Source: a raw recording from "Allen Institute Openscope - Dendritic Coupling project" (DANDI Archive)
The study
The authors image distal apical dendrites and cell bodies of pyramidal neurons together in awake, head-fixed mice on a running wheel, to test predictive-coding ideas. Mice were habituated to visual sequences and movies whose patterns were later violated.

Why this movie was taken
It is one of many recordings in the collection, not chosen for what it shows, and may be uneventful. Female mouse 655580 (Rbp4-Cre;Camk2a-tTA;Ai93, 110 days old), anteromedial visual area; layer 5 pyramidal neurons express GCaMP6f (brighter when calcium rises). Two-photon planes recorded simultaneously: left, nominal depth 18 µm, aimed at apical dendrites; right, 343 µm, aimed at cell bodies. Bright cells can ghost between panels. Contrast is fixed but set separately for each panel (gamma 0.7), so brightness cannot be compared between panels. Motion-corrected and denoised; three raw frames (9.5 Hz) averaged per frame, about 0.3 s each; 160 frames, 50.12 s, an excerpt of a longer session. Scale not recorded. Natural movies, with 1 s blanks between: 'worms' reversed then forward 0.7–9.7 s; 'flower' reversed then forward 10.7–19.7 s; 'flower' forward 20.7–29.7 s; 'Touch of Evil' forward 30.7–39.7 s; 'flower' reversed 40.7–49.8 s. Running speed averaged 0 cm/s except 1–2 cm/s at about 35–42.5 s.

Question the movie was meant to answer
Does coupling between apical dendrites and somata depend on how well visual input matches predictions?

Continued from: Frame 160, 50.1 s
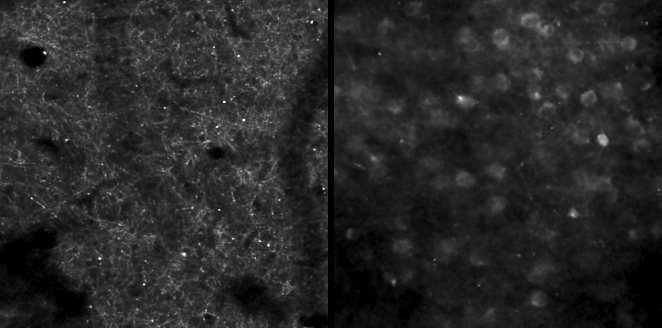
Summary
Layer 5 pyramidal neurons receive much of their feedforward and local input near the soma, while feedback arrives largely on tuft branches in layer 1. Backpropagating and dendritic calcium spikes can link the two zones, and GCaMP6f reports the resulting calcium. Firing was mostly sparse, broken by group events at 7.6, 15.4, 23.0, 30.3 and 38.1 s. The brightest soma burst at 3.8–4.1, 27.7, 32.2 and 34.0 s, and the same short, thick tuft segment lit each time. Tuft segments flashed most widely at 29.3, 39.1 and 40.7 s. The 15.4 s group had only modest tuft change. The group recruited from 38.1 s stayed active until about 41 s, during the only running, with a modest diffuse rise in both planes, and many of its cells fired again at 46–47.6 s with the mouse still. A similar deep-plane rise at 29.9–31.2 s came without running. By 50.1 s most cells were dim, although one compact soma was still raised.

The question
This movie does not answer the question, but it gives repeated, plausible somatic-tuft pairs. The brightest soma and its segment rose together at 0.9 s and in all four bursts, with one more match within a frame near 47.6–47.9 s; the segment was otherwise dark. One set of tuft branches flashed at 11.7, 13.2 and 29.3 s, each time with an out-of-focus glow at one deep-plane spot. A blurred soma fired three times with declining strength, at 41.6, 43.2 and 44.4 s, and its tuft segments responded strongly, weakly and not at all. The pair at 33.4 s rests on one event, because a weaker burst of that soma at 27.7 s left the branches dark. The long process seen at 43.5 s also filled at 12.3–12.6 s with the mid-field soma silent, so that pairing probably fails. No trunk was traced. Nor can prediction be tested: which clips the mouse expected is not given, reversed and forward playback are not established as violation and match, and there are few repeats.

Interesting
First, coupling looks graded: strong bursts reach the tuft and weak ones may not. This fits mouse V1, where almost all tuft events appear at the soma but about 40% of somatic events fade on the way up (PMC6974354). Confidence is moderate for the brightest soma and low for the others. Tracing tufts to somata through a z-stack, or labelling sparsely, would test it.

Second, some tuft flashes had no clear in-focus soma (22.7, 31.5 and 49.5 s). Dendritic spikes with little somatic output are possible, but unseen parents are more likely, because branch-specific events were under 3% of tuft transients in that study and GCaMP6f can miss weak somatic firing.

Third, I find no evidence that particular images drove the tufts. Flashes came about 1 s into both reversed flower showings, but in different branches, and the one long process that repeated did so about 1 s apart in movie time. The 15.4 s group began near the presumed reversed-to-forward switch, but the worms switch here recruited few cells, and four such or opposite switches in two other mice showed no clear burst. A switch in V1 of this mouse had more onsets than most of its recording, so many repeats compared with time-shuffled events are needed.

Fourth, the brightest soma lost half its signal in about 1.6–2.2 s, against under 1 s in most cells measured, yet at rest it was only slightly brighter than several neighbours. Prolonged firing could explain this as well as heavy expression or poor health. Patching it to match spikes to calcium would help.

